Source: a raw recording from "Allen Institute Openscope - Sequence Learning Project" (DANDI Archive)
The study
Head-fixed mice on a running wheel passively watch three 2 s natural movie clips (A, B, C) while a two-photon microscope images four visual cortical areas at two depths each. Random-order sessions come before and after training on the fixed sequence A-B-C, to ask whether cortical neurons come to predict a learned sequence and whether several areas do so.

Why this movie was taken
It is one recording of many, from a random-order session with no earlier training on record; it was not chosen for what it shows. Awake male mouse 680787 (96 days, Cux2-CreERT2;Camk2a-tTA;Ai93), anteromedial visual cortex (AM), 169 µm deep, 54 min into the session. GCaMP6f in upper-layer excitatory neurons brightens when a cell fires. Left: fluorescence, fixed contrast. Right: the same field as dF/F against each pixel's median in this clip, 0% (black) to +45% (white); flickering speckle is noise. Pixel 1.2 µm; 142 frames, about 0.42 s apart, 0 to 59.26 s, each averaging 4 raw frames, so fast events are blurred. Motion-corrected; smoothed. Stimuli change every 2 s (0.8, 2.8 s and so on); grey screen starts at 6.8, 24.8, 26.8, 44.8 and 48.8 s. Mean running speed is 0 cm/s until 51 s, then 1, 2 and 0 in successive 3 s bins.

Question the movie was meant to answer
Which cells, if any, change brightness, when, and is there any relation to the clips, grey screen or running?

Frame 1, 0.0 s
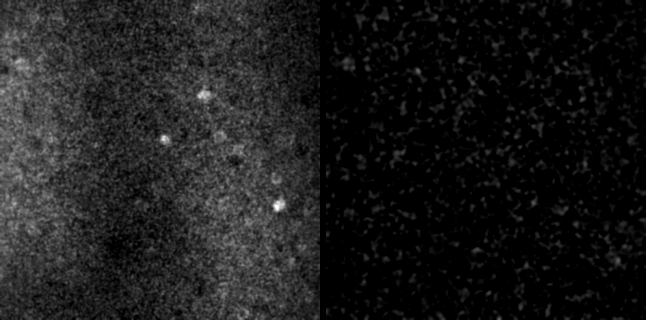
Upper-layer excitatory neurons of AM, a higher visual area, are nearly silent at this moment. These Cux2-lineage pyramidal cells receive input from primary visual cortex, thalamus and other cortical areas, and excite one another and local inhibitory cells. When one spikes, calcium enters through voltage-gated channels and binds GCaMP6f, so its soma brightens quickly and then fades over roughly a second as calcium is cleared. In layer 2/3 generally, firing is sparse, and most cells ignore most images. The clips test whether particular cells are driven by particular scenes. Because order is random and no training is on record, responses here would give a baseline against which learned prediction could later be judged.

A few somata stand out from a dim haze of labelled dendrites and axons, yet none rises clearly above its own median in dF/F, where only speckle appears. Their brightness therefore reflects resting fluorescence rather than a burst now. Some are faint rings, as expected when GCaMP fills cytoplasm but not the nucleus; the brightest look filled, perhaps from strong expression or indicator in the nucleus. The broad darker band is probably the shadow of an overlying vessel. The mouse is still, so running is not contributing drive.

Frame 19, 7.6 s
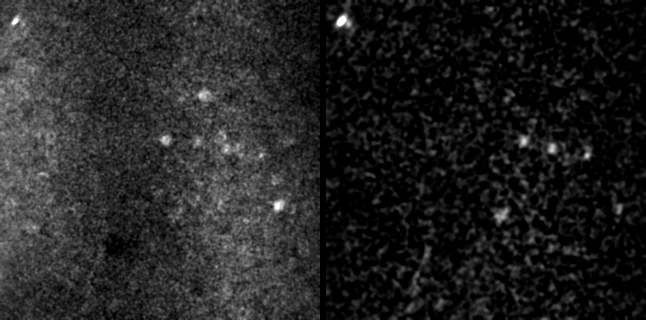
Several neurons become active together about 0.8 s after the screen turns grey, the second group event of this stretch. At 7.6 s three compact somata in a loose row and a fourth below them rise above their medians. A fifth source near the field corner, barely visible before, saturates dF/F, as a burst of spikes would make it. The first group came at 4.2 s, 1.4 s into clip A: two neighbouring somata rose strongly, at least one saturating, while a third soma near them and several scattered cells rose more weakly. The brightest was only slightly weaker at 4.6 s and nearly gone by 5.0 s, a graded decline that suits calcium clearance after several spikes. A single soma near the edge fired at 5.9 s, and weaker cells flickered at 1.3, 2.9 and 6.3 s. The steadily bright somata barely change, so their resting brightness is a poor guide to firing.

The 7.6 s group may be responding to clip offset or the luminance change, perhaps amplified by recurrent excitation, but one coincidence cannot exclude spontaneous activity, and the 4.2 s group needed no grey. The resting somata keep their form, so axial brain movement is not evident. Wheel speed is zero, so running does not explain it. The grey onset at 24.8 s offers a test: true offset cells should return.

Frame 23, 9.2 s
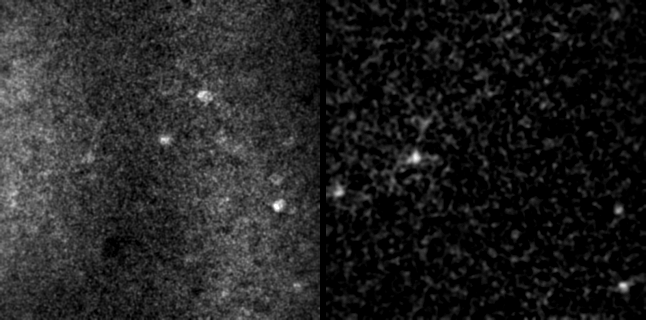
Activity passes from cell to cell rather than persisting in a fixed group. The three somata in a row and the fourth below them are back near baseline by 8.0 s, while the corner source lasts until about 8.0 s and is gone by 8.4 s. A small cell beside a steadily bright soma, faint at 7.6 s, climbs to a peak at 8.4 s and fades through 9.2 s. That graded course is a convincing calcium transient, probably a short burst late in the grey period. The group's one-frame appearance, together with the thin process, is weaker evidence and leaves axial motion open.

A clip replaces grey at 8.8 s. A ring-shaped soma at the field edge saturates then, but it was already faintly raised at 8.4 s, so onset may not have triggered it. At 9.2 s two new cells brighten; one appears to light short branches, perhaps proximal dendrites, though surrounding haze also rises, so motion could contribute. Wheel speed remains zero.

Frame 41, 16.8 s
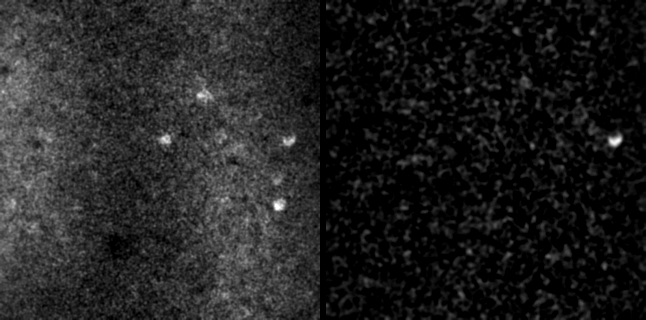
Single neurons keep firing in turn across these clips, with quiet stretches between them. A corner soma saturates dF/F by 10.1 s, 1.3 s into the clip A begun at 8.8 s, and at 10.5 s a thin process beside it brightens too, probably its dendrite. Its signal then falls step by step and is nearly gone by 12.2 s, so calcium is clearing across the clip change at 10.8 s. That change repeats clip A, yet the soma is not driven again. A weaker cell near the left edge flickers at 10.5 and again at 11.8 s. A ring-shaped soma at the lower edge saturates at 13.0 s and is gone by 13.4 s, when the field is almost silent. A spot smaller than a soma near the edge lights at 12.6 s and again, more strongly, at 15.1 and 15.6 s, probably one active process or the cap of a cell.

The soma with surrounding haze at 9.2 s returns at 13.0 s, each time within about 0.4 s of a clip starting, though clip A the first time and clip B the second. That could be a repeated onset response, but haze rises both times, so axial motion remains possible. By 16.4 s a resting-visible cell has already brightened, and at 16.8 s it stands out as a crescent, its nucleus dark; the clip starting at 16.8 s therefore cannot have triggered it. The mouse is still throughout.

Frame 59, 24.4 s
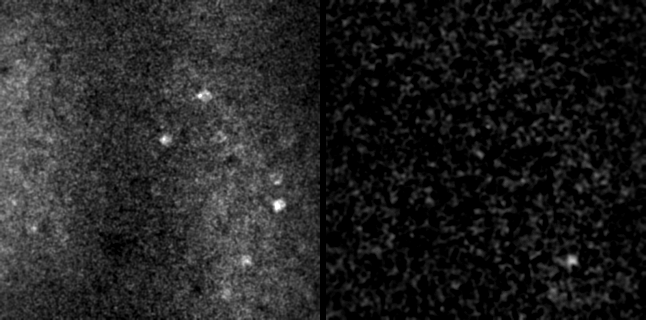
The AM network falls almost silent. The crescent-shaped neuron has returned to baseline by 17.2 s, so its firing stopped soon after 16.8 s and its calcium was cleared without renewal. At 18.1 s, about 1.3 s into clip A, two other somata brighten moderately. The lower one sits where the strongest cell of the 4.2 s group fired, 1.4 s into an earlier clip A, which hints at a preference for a late scene; the clip A presentations at 8.8 and 10.8 s, however, did not recruit it. A thin, broken trail runs from the upper soma toward the lower, probably a dendrite filling with calcium, though it does not show that the two are connected. Both are gone by 19.3 s.

No cell rises strongly from 19.3 to 23.1 s, despite clip changes at 18.8, 20.8 and 22.8 s. A clip change therefore does not reliably recruit a large, lasting response here, though brief, weak transients could be missed. Sparse firing and local inhibition could both contribute.

A soma at the lower edge brightens at 24.0 s and fades, and at 24.4 s a neighbouring lower soma takes over. Both are late in a clip and before the 24.8 s grey onset, so grey cannot have triggered them. Wheel speed is still zero.

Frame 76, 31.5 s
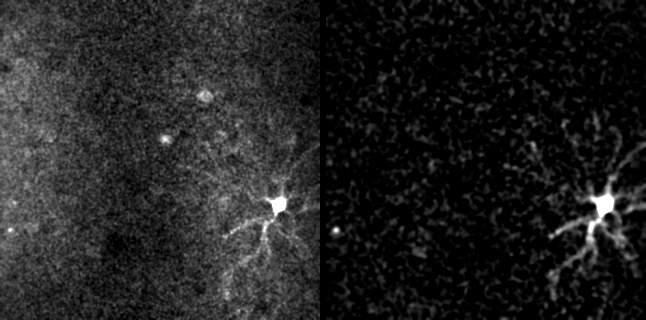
One neuron fires a strong burst and its calcium signal fills the dendritic tree. The steadily bright soma, at its median through 30.7 s and at most slightly raised at 31.1 s, saturates dF/F by 31.5 s, with branches reaching over a hundred micrometres. Back-propagating spikes probably opened calcium channels along these branches, perhaps helped by strong synaptic input. Other bright somata stay put and do not rise, so axial motion cannot explain it. This cell's bright resting state did not mean it was unresponsive. A compact spot near the opposite edge also brightens, where a similar spot lit at 12.6 and 15.1 s, probably a process crossing the plane.

Clip A began at 30.8 s, so the burst grew within about 0.7 s of its onset and could be a response to it. The same clip had started at 28.8 s without exciting this cell, so clip A alone is not enough to drive it.

The grey test fails: from 24.8 to 28.6 s the group from 7.6 s does not return, weakening the offset idea. The lower soma from 24.4 s is quiet by 24.8 s but brightens again at 27.3 s, during the grey period, so it can fire without a clip. Separate edge somata fire at 26.1, 29.4 and 30.3 s. Wheel speed remains zero.

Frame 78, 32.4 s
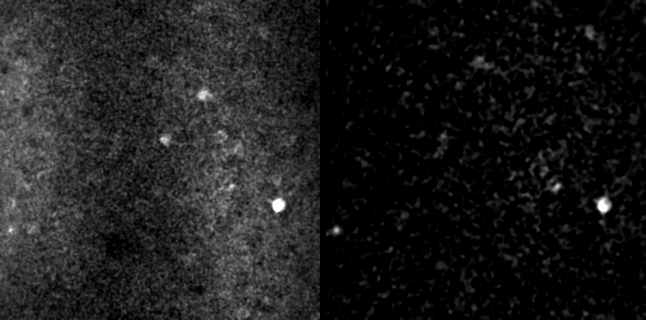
The large burst ends and its calcium clears first from the dendrites. The branches that were filled at 31.5 s have sunk into the noise by 31.9 s, while the soma still saturates dF/F; by 32.4 s the soma is smaller and no longer uniformly saturated, so it too is recovering. Thin dendrites have more membrane per volume, so pumps and exchangers probably empty them faster than the cell body. The comparison is only partial, because saturation hides the soma's early decline. Without new dendritic filling, the cell is probably no longer firing strongly, although the clip runs until 32.8 s. If the clip drove the burst, the drive was brief.

Other neurons take brief turns. A soma above the bursting cell lights at 31.9 s and is almost gone by 32.4 s, when a small source beside the ring-shaped somata brightens weakly. The spot near the opposite edge fades more slowly. These staggered signals do not show that one cell drove another. The wheel remains still.

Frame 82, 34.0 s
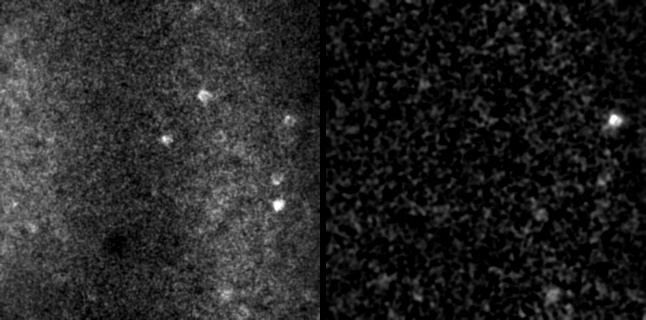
The bursting neuron finishes recovering as other cells take over the sparse firing. Its soma signal shrinks at 32.8 s, is weak by 33.2 s and is close to baseline by 34.0 s, about 2.5 s after the burst was first seen. This decline crosses the clip change at 32.8 s without a rebound. That change simply repeats clip A, the clip during which the cell burst, so a fresh presentation gives no visible sign of re-exciting it strongly; a reliable response to clip A should have returned.

Two separate sources brighten at 33.2 s, within about 0.4 s of that change: one between the two steadily bright somata, the other among the fainter cells. Both have weakened by 33.6 s, as expected after a few spikes. They could be onset responses, but a single pairing cannot separate that from chance.

At 34.0 s a soma near the field edge, only faintly raised at 33.2 s, rises strongly about 1.2 s into the clip. This delay would suit a neuron tuned to a later scene, though spontaneous firing fits equally well. The steadily bright neurons hold position and the mouse is still, so neither axial motion nor running readily explains this rise.

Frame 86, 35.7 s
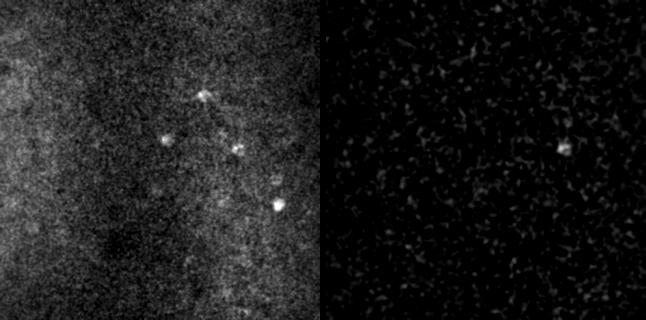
Sparse firing briefly becomes a loose cluster of active neurons, then thins again. At 34.5 s, about 1.7 s into the clip, the edge soma is joined by a close neighbour, two cells farther along and one distant cell. The latter three are back near baseline by 34.9 s, while the edge soma stays strong until then and fades by 35.3 s, so it probably fired repeatedly rather than once. Shared input from a late scene could recruit such a group, but so could spontaneous activity.

At 34.9 s a ring-shaped soma and a smaller adjoining source brighten strongly together, and both weaken by 35.3 s. They may be two neurons with common input, or one soma and a process. The clip changed at 34.8 s, leaving little time for a visual response. A resting-visible soma dims then, so axial motion may contribute, although the graded fading favours calcium. By 35.7 s only another cell is active, and the mouse remains still.

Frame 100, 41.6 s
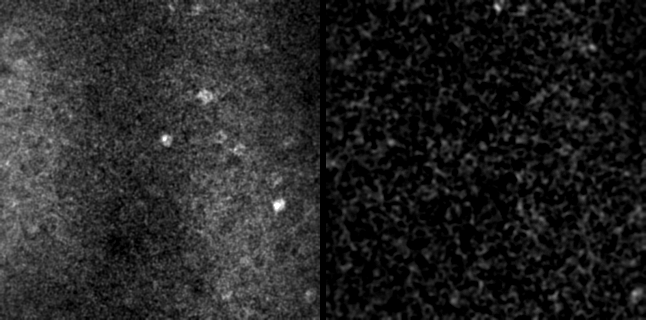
The AM neurons stay sparsely active for most of this stretch, then a weaker rise spreads through the tissue around them. The cell active at 35.7 s is quiet by 36.6 s, and no soma clearly rises at 37.8 s, a second into a clip. At 38.7 s two of the steadily bright somata brighten moderately together, the lower one mostly along one side. The clip changes at 38.8 s, too late to explain this, so spontaneous firing or late-clip drive fits better. Both are at baseline by 39.5 s, when a spot smaller than a soma saturates near the edge and fades at 39.9 s. It lies where a spot lit at 15.1 and 31.5 s, so one process, or the cap of one cell, probably fires repeatedly.

By 41.6 s the dF/F background is raised across much of the field and two edge sources brighten moderately. Shared input to dendrites and axons 0.8 s into a clip could do this. The upper resting soma looks altered, but the other resting somata keep their form, so a shift of the whole imaging plane is a weaker alternative. The wheel remains still.

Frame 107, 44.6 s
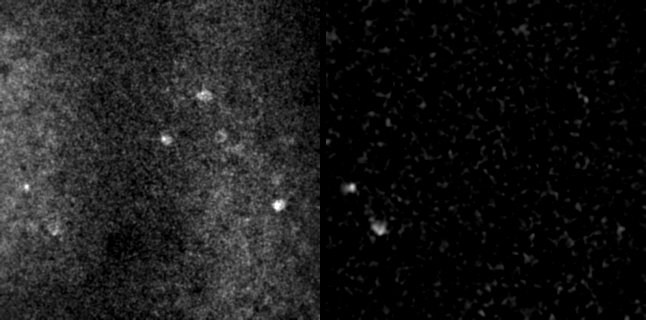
The tissue-wide rise subsides while individual AM neurons keep taking brief turns. The dF/F background falls unevenly and is low by 44.1 s, late in the clip, when almost no soma is active. Dendrites and axons may have lost shared input. The ring-shaped resting somata look much the same at 41.6 and 44.1 s, so they give no sign that a shift of the imaging plane caused the fall.

An edge soma fires at 42.0 s and is quiet by 42.4 s. At 42.9 s a ring-shaped soma and another source at the opposite edge rise strongly together. The clip changed at 42.8 s, leaving little time for a visual response, so spontaneous or late-clip drive is more likely. The ring is gone by 43.3 s while the edge source fades, and at 43.7 s only weaker sources appear.

At 44.6 s a compact source and a nearby crescent-shaped soma brighten from near baseline. The compact source lies where a cell flickered at 10.5 and 11.8 s, so it probably fires repeatedly. Grey begins at 44.8 s, so it cannot have triggered them; the immobile mouse makes running unlikely too.

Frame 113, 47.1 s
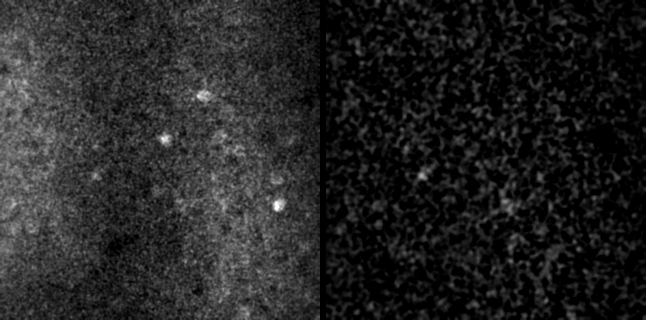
The AM neurons fall silent through the grey screen, giving a second failure of the offset test. The compact source and crescent-shaped soma from 44.6 s are both at baseline by 45.0 s, and no soma clearly rises from then until 46.7 s. The group seen at 7.6 s does not return at the equivalent delay after this grey onset either, so spontaneous firing explains that group better than clip offset. Losing both signals together within 0.4 s is quick, but most transients so far have been above background in one sample only, as a spike or two with fast clearance of calcium would produce.

At 47.1 s, about 0.3 s after a clip replaces grey, a small source brightens modestly and a second rises weakly, while the surrounding dF/F rises broadly. Clip-driven input to dendrites and axons could do this, but a weaker rise at 46.2 s came during grey, so a clip is not required. The ring-shaped resting somata keep their form at both times, so plane motion is not evident; ongoing input to the neuropil or a change of arousal without running could also lift the background. The mouse remains still.

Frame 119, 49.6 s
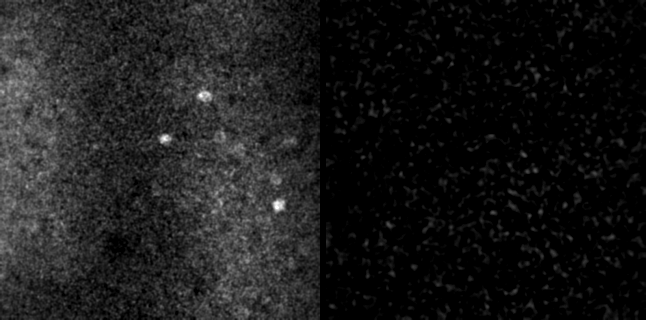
AM is almost silent again by 49.6 s, 0.8 s into the new grey screen, and the group from 7.6 s is absent at that same delay. Another failed test makes a consistent offset response by that group still less likely.

The broad rise at 47.1 s largely subsides by 47.5 s, though the clip continues, so it was not sustained visual drive. A weak source flickers at 47.1, 47.5 and 48.3 s, too faintly to establish repeated firing. A spot much smaller than a soma lights strongly at 47.9 s and is gone by 48.3 s, at the place where one lit at 15.1, 31.5 and 39.5 s. It is probably one process, or the cap of one cell, that fires repeatedly without a fixed relation to the clips.

Two clearer transients straddle the 48.8 s grey onset. A small source beside the upper bright soma peaks at 48.8 s and fades through 49.2 s, so it probably fired before grey could drive it. A ring-shaped soma is faint at 48.8 s, strong at 49.2 s and gone by 49.6 s. Grey may have boosted it, but its rise had already begun; the abrupt loss could include a small axial shift. Running remains absent.

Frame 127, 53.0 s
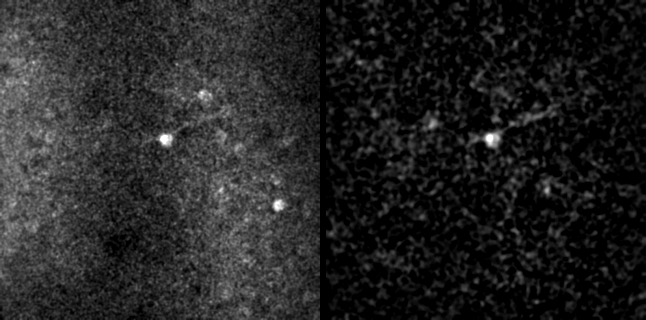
The AM network leaves its near-silence as the mouse begins to move, and one neuron then fires strongly. No cell clearly rises at 50.0 or 50.9 s. From 51.3 s, half a second into the clip begun at 50.8 s, the dF/F background lifts and weak sources take turns. Arousal can raise or lower cortical activity, depending on the area and on time since its onset (PMC5883328). The resting somata largely keep their form, so brain movement is a weaker alternative. A spot smaller than a soma saturates at 52.1 and 52.5 s and is fading at 53.0 s, probably a process or the cap of a cell.

At 53.0 s the steadily bright soma below the upper one saturates, and a thin dendrite lights for about 75 micrometres, resembling the burst at 31.5 s. Back-propagating spikes probably carry calcium entry outward. The clip changed at 52.8 s, leaving little time for visual drive. Mean speed is 1 cm/s in this bin, so running is now a possible influence, but one pairing cannot establish it.

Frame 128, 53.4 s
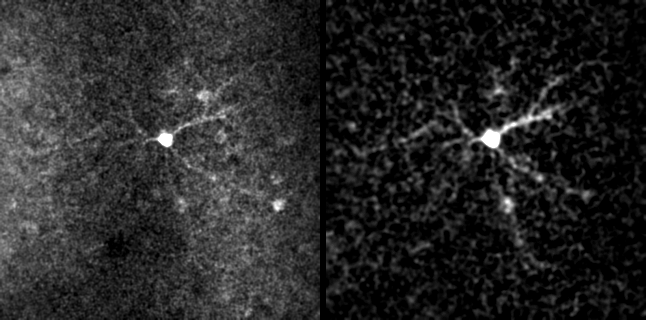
The neuron below the upper bright soma keeps firing, turning the event at 53.0 s into a strong burst. Its whole soma now saturates dF/F, and the one clear dendrite has become a branching arbor on several sides, reaching well over a hundred micrometres. Back-propagating spikes cross such branches in milliseconds, so the branches seen only now probably accumulated detectable calcium as spikes summed, rather than showing a slow wave moving outward. The other bright somata stay in place, making axial motion a poor explanation for the arbor.

A compact source below brightens too, with a thin process continuing beyond it. The process lights with the arbor and is probably another branch of the bursting cell, passing close to what may be a second neuron. Two weak sources from 53.0 s have faded and few other somata rise, yet the dF/F background is high even away from the arbor, so input to dendrites and axons may be rising more widely.

The burst grows 0.2 to 0.6 s into clip A, so visual drive is more plausible than at 53.0 s. Slow running or arousal could have added gain, and spontaneous bursting is not excluded.

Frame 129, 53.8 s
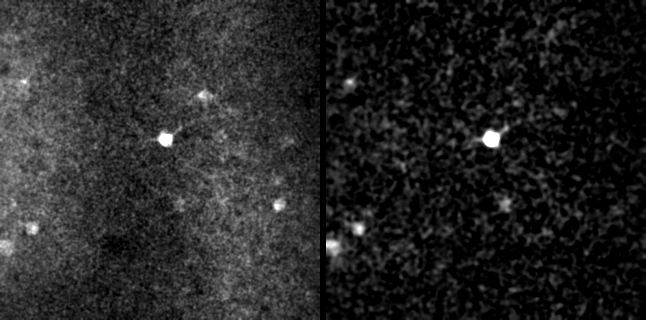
The bursting neuron has probably stopped firing strongly, and its calcium is draining from the dendrites first. Within about 0.4 s nearly the whole arbor has sunk into the noise, leaving two short stubs on a soma that still saturates dF/F. This repeats the order seen after the 31.5 s burst. The surviving stubs support the surface-to-volume explanation, because thick proximal dendrites should empty more slowly than thin distal ones, although saturation still hides any early decline in the soma. The compact source below weakens but outlasts its thin process and the arbor, which favours a separate soma over a branch of the bursting cell.

Three sources near the opposite edge, quiet at 53.4 s, now rise about 1 s into the clip, two of them strongly. The resting somata hold position, so firing explains them better than axial motion. They could reflect a later scene, arousal during slow running, or spontaneous activity; their timing alone cannot separate these.

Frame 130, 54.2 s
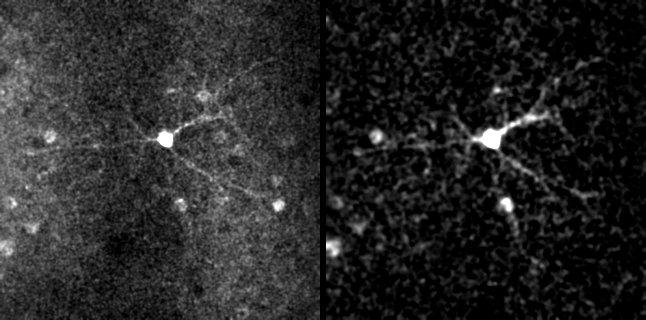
The neuron that burst at 53.0 s fires again. Its soma still saturates dF/F and its arbor has refilled within about 0.4 s, with a thick beaded trunk and thinner branches reaching well over a hundred micrometres. Renewed spikes explain this, adding calcium to dendrites that had emptied while the soma remained loaded. The glow around the saturated soma also brightens on sides away from the large dendrites, as it should if the soma itself gained calcium.

The upper resting soma now looks like a ring, where at 53.8 s it looked filled, but the other resting somata keep their form. A shift of the whole imaging plane is therefore a poor explanation for the arbor's return.

The compact source below brightens again with the arbor, and so does the thin process descending beside it. The process probably belongs to the bursting neuron, while the compact source looks like a separate cell that may share its input. Another ring-shaped soma rises as one edge source fades and another disappears. Clip A is 1.4 s old and the mouse is running slowly, so scene and arousal cannot be separated.

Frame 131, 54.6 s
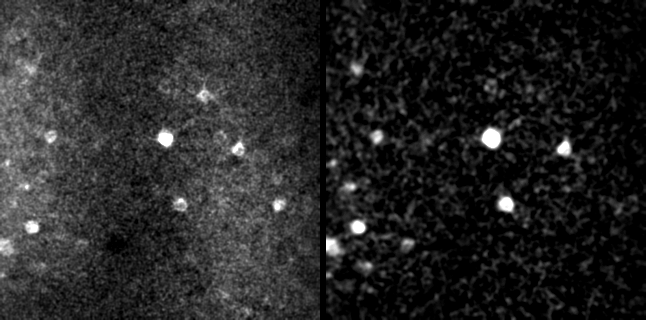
Firing spreads to more AM neurons at once than at any earlier moment, while the bursting neuron empties its dendrites a second time. About a dozen sources outside its arbor are raised, against one or two at most earlier moments. A soma to the side of the bursting cell and another near the opposite edge rise strongly from near baseline or a weak level, with several fainter cells around the latter. The compact source below is now a whole, ring-like cell body in fluorescence, which makes it a separate neuron rather than a branch. The resting somata keep their form, so these are probably active cells rather than cells moving into the plane.

The bursting soma still saturates dF/F, yet the trunk that saturated in places at 54.2 s has shrunk to a faint fragment. The glow around the soma is stronger than at 53.8 s, when the arbor was also gone, so calcium was added between those moments. That supports a second round of spikes near 54.2 s, followed by rapid clearance from thin dendrites.

This recruitment falls about 1.8 s into clip A and during running at about 2 cm/s. A late scene, arousal or shared spontaneous drive could produce it; the next clip starts at 54.8 s and cannot be the trigger.

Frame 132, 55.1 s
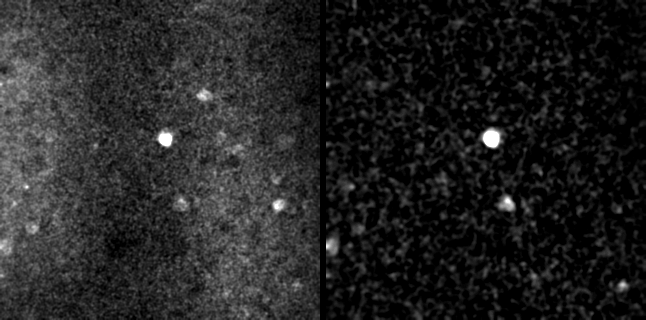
The neuron that burst at 53.0 s still holds high calcium while many of its neighbours drop out. Its soma has now saturated dF/F for about 2 s, whereas the soma signal after the 31.5 s burst was already weak by 1.7 s. The second round of spikes near 54.2 s, which the single earlier burst lacked, is the likely reason. No arbor is visible now and the glow around the soma is weaker than at 54.6 s, so the cell has probably stopped firing strongly and is clearing calcium.

The soma to its side and the strong one near the opposite edge, about 50% above baseline at 54.6 s, fall to roughly 10% within 0.4 s, and the compact neuron below drops by about half. Such abrupt losses are common among the brief transients of this recording, and the resting somata keep their form, so the end of firing with fast clearance explains them better than axial motion, although small shifts during running cannot be excluded.

The next clip A began at 54.8 s, yet only a small source near a corner newly brightens, so its onset has not yet brought broad recruitment.

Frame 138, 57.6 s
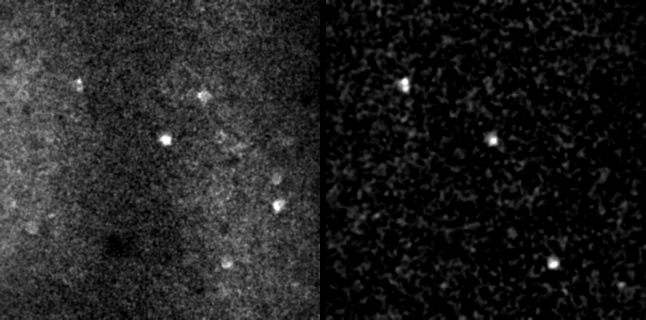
The neuron that burst at 53.0 s unloads its calcium while other AM cells take turns. Its soma signal shrinks steadily from 55.5 s but is still clearly raised at 57.6 s, 4.6 s after the burst appeared, whereas the 31.5 s burst cleared in about 2.5 s. Its dendrites stay dark throughout and the glow around the soma falls smoothly, so the long recovery probably reflects the extra calcium loaded near 54.2 s rather than continued strong firing.

The compact neuron below does the opposite: it climbs to a peak at 55.9 to 56.3 s, 1.1 to 1.5 s into its clip A, and is nearly back to baseline by 57.2 to 57.6 s. This divergence shows that the two cells can fire independently. At 55.9 s an edge cell also saturates, and the small neuron beside the cell that burst at 31.5 s, last strongly active at 8.4 s, rises too, so several cells share this moment. A corner source peaks at 55.5 s and fades gradually.

A lower soma starts rising by 56.7 s, as clip A repeats, too close to assign a trigger, and another brightens by 57.6 s. Mean speed has returned to zero from 57 s, but arousal can outlast movement, so neither cell shows independence from running.

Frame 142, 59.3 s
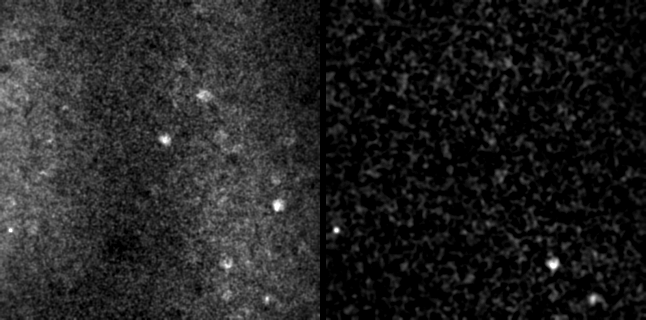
The neuron that burst at 53.0 s finally returns to near baseline by 59.3 s, about 6 s later. Its soma, still clearly raised at 57.6 s, then faded in small steps, so slow clearance of a large calcium load, perhaps with a few late spikes, probably prolonged the signal.

The two-lobed upper source fades through 58.0 s, a plausible calcium decay. The lower soma instead falls from near saturation almost to baseline within 0.4 s and returns as a ring at 59.3 s, so axial motion may contribute. Its return 0.5 s into a clip, after its earlier rise near 56.8 s, hints at an onset response, but it was absent at many other changes. A spot smaller than a soma appears at 58.4 s, before the 58.8 s change, and stays bright. It lights at the place used by the spot at 15.1, 31.5, 39.5 and 47.9 s, so it is probably one repeatedly active process or the cap of one cell.

Over this minute, AM cells mostly fired sparsely and in turn, without consistent responses to grey or to each clip. The busiest seconds, with one long burst, coincided with slow running, which cannot establish cause.

